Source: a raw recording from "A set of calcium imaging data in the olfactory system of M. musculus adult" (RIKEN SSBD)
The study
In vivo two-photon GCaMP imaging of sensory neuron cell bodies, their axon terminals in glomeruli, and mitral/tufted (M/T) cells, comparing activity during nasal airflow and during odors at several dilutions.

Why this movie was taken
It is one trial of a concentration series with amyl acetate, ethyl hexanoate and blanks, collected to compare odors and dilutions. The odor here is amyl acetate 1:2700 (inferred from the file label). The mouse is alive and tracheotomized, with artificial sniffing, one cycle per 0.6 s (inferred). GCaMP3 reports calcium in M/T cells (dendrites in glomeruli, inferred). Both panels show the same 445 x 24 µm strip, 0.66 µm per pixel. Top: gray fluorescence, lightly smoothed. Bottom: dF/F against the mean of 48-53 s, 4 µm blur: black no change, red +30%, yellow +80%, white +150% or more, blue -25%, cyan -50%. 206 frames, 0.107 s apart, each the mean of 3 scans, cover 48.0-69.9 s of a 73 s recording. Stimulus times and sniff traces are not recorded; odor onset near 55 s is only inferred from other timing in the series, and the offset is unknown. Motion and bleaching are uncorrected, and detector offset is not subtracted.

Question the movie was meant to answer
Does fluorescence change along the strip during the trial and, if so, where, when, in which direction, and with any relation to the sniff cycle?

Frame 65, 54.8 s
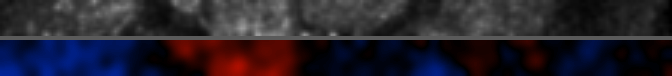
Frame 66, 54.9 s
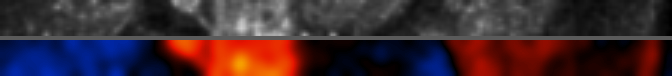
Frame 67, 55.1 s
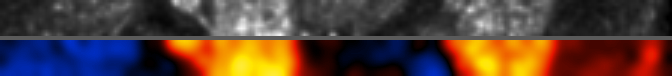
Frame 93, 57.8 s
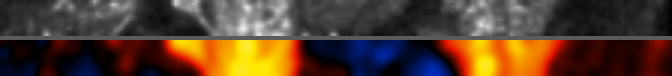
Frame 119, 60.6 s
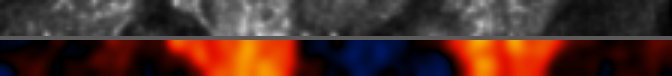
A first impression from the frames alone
The two odor-driven glomeruli exchange rhythms at the presumed odor offset. Seen: from about 55.7 to 60.9 s the second glomerulus pulses every 0.6 s with large swings, while the first stays on a plateau with small ripples. After about 61.5 s the second decays almost smoothly. The first then pulses between roughly 35-45% and 70-80%. Both receive the same nasal airflow, so sniff locking is not a fixed property of a glomerulus. Inference: drive or indicator saturation could hide sniff locking in the first during odor. A different receptor affinity could make falling odor move one glomerulus into its sensitive range and the other below threshold. The first's ripples already grow near 59.5-60.2 s as its envelope declines, which favours release from saturation. My notes record the same exchange at 1:900.

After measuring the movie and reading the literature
Two glomeruli swap sniff rhythm when odor ends
While amyl acetate is on, one patch of relay-cell dendrites in a mouse's smell center pulses with every sniff and another glows almost steadily, and at the presumed end of the odor they swap, in both of two trials examined from one mouse; indicator saturation does not account for it, but the cause was not tested.

No test of cause was possible: the dataset has no odor or airflow trace for these trials, no matched terminal imaging and no block of inhibition. Odor offset, near 61.2 s, is inferred.

Seen. The exchange is real in 2 of 2 amyl acetate movies. G2's sniff amplitude drops from 0.295 of baseline late in odor to 0.022 after, and G1's rises from 0.154 to 0.294 (1:2700); 1:900 agrees. G1 also switches in 2 of 2 ethyl hexanoate movies, where the leftmost glomerulus takes G2's part, and does not switch in the one blank, which is twice as bright and so imperfectly matched.

Averaging three scans per frame leaves about 5.6 samples per cycle and acts equally in every window, so it cannot create the change. The gray panel's gamma and unknown black level alter percentages; the bottom panel gives the same switch. The excerpt stops before the recording ends, so recovery is not seen. Motion and clipping are negligible.

The favoured saturation reading fails as proposed. At equal mean brightness G1's rhythm is 2.0-2.6 times larger after offset in both amyl movies and both panels, and in ethyl hexanoate it does not grow as brightness falls.

The middle glomerulus, unexcited by either odor, loses rhythm in 4 of 4 odor trials and regains it at the same time, with unchanged timing. This suggests an airflow rhythm that odor damps and offset releases, as airflow alone is known to drive bulb cells. 

Measurements against that reading: amyl acetate does not damp the left glomerulus (2 of 2). Late in amyl acetate G1's absolute rhythm is 1.47 and 0.94 times its starting value, so damping there is relative to brightness. The rebound, 1.7-3.1 times in G1, shrinks to 1.3-1.7 as a fraction of brightness, and in the middle glomerulus it fades, to no excess by 64.5 s in one movie. G1 timing moves by 19 to 39 ms between before and after. G1 stays elevated for 8 s after amyl acetate, which lingering odor would explain better. 

So "sniff locking is not a fixed property of a glomerulus" holds here for G1, G2 and the left glomerulus, but the nearest paper opened already reports phasic and tonic coupling varying by odor and glomerulus. What remains possibly new is the switch within one trial at offset, shared with an unexcited neighbour. The likely source paper was not readable and may show it.

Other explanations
1. Saturation as a single modulation-versus-mean curve: under 5%. Seen for it: ripples grow as brightness falls in amyl acetate. Against: at matched mean the rhythm is 2.0-2.6 times larger after offset, 2 of 2 amyl movies, in both panels. It may contribute in the first 2 s.

2. Residual odor in G1's sensitive range and below G2's threshold: about 20%. For: long elevated G1 mean; G1 timing after amyl acetate is not the pre-odor timing. Against: the middle glomerulus rebounds without odor excitation; 1:2700 and 1:900 switch alike. Needs an odor trace.

3. Damping or adaptation in the sensory neurons: about 25%. For: the left glomerulus, excited by ethyl hexanoate, afterwards drops to -0.25 and -0.30 with rhythm 0.01-0.03 (2 of 2). Against: the middle glomerulus shows no excitation. Odor block of its receptors remains possible. Needs terminal imaging.

4. Changed airflow at switching: about 5%. Against: left glomerulus keeps its rhythm in amyl acetate; blank shows no exchange, though the far-right region responds from about 55 to 61.3 s, as if something switched. The blank is twice as bright, so it is not a matched control.

5. Motion, bleed, clipping: under 2%. The middle is at -0.05 while G1 is at +1.9.

The rest, about 5%, is unassigned.

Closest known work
Nearest, PMC8059884 (opened, passages): glutamate signals on mitral/tufted dendrites. Same: for one odor some glomeruli are coupled to respiration and others tonic; one glomerulus can be coupled for one odor and not another; prolonged increases after offset. It already makes the broad point that coupling is not fixed to a glomerulus. Differs: glutamate, awake breathing for that claim; no switch at offset in the passages read.

PMC3027679 (opened, passages): rat mitral/tufted cells take a respiratory rhythm from deodorized airflow. Same: airflow drive. Differs: no switch at odor offset in the passages read.

PMC13116878 (opened, passages): cites Iwata 2017 for airflow responses in about 50% of glomeruli in sensory axons and 80% in mitral dendrites. Differs: slow basal activity.

PMC6397952 (opened, passages): mitral/tufted responses to increments or decrements of concentration. Differs: spike counts.

PMC3610170 (opened, passages): offset responses from sniff bursts in awake mice; sniffing is artificial here.

PMC7378796 (opened, passages): sniff locking in bulb calcium signals.

PMC4672005, PMC4585128, PMC8474650: seen in search, not opened.

Left as possibly new: the within-trial switch at offset and its sharing with an unexcited neighbour.

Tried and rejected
Saturation at matched mean (rejected). Motion and drift (rejected). Clipping (negligible). Mixed sub-regions (rejected). Frequency doubling as a hidden rhythm: second harmonic stays small in most windows, but in ethyl hexanoate the early-odor G1 second harmonic (0.045, 0.036) equals or approaches the fundamental (0.055, 0.031), so those low early values are not a clean sinusoid; a polynomial trend on a fast decay may cause this. Claim of a 2-3 fold rebound for at least 8 s: withdrawn as unit-dependent. A 1.655 Hz fit drifted in phase and was replaced. A check failed on a library argument and was rerun. Not runnable: odor trace, airflow trace, terminal imaging, trial repeats.

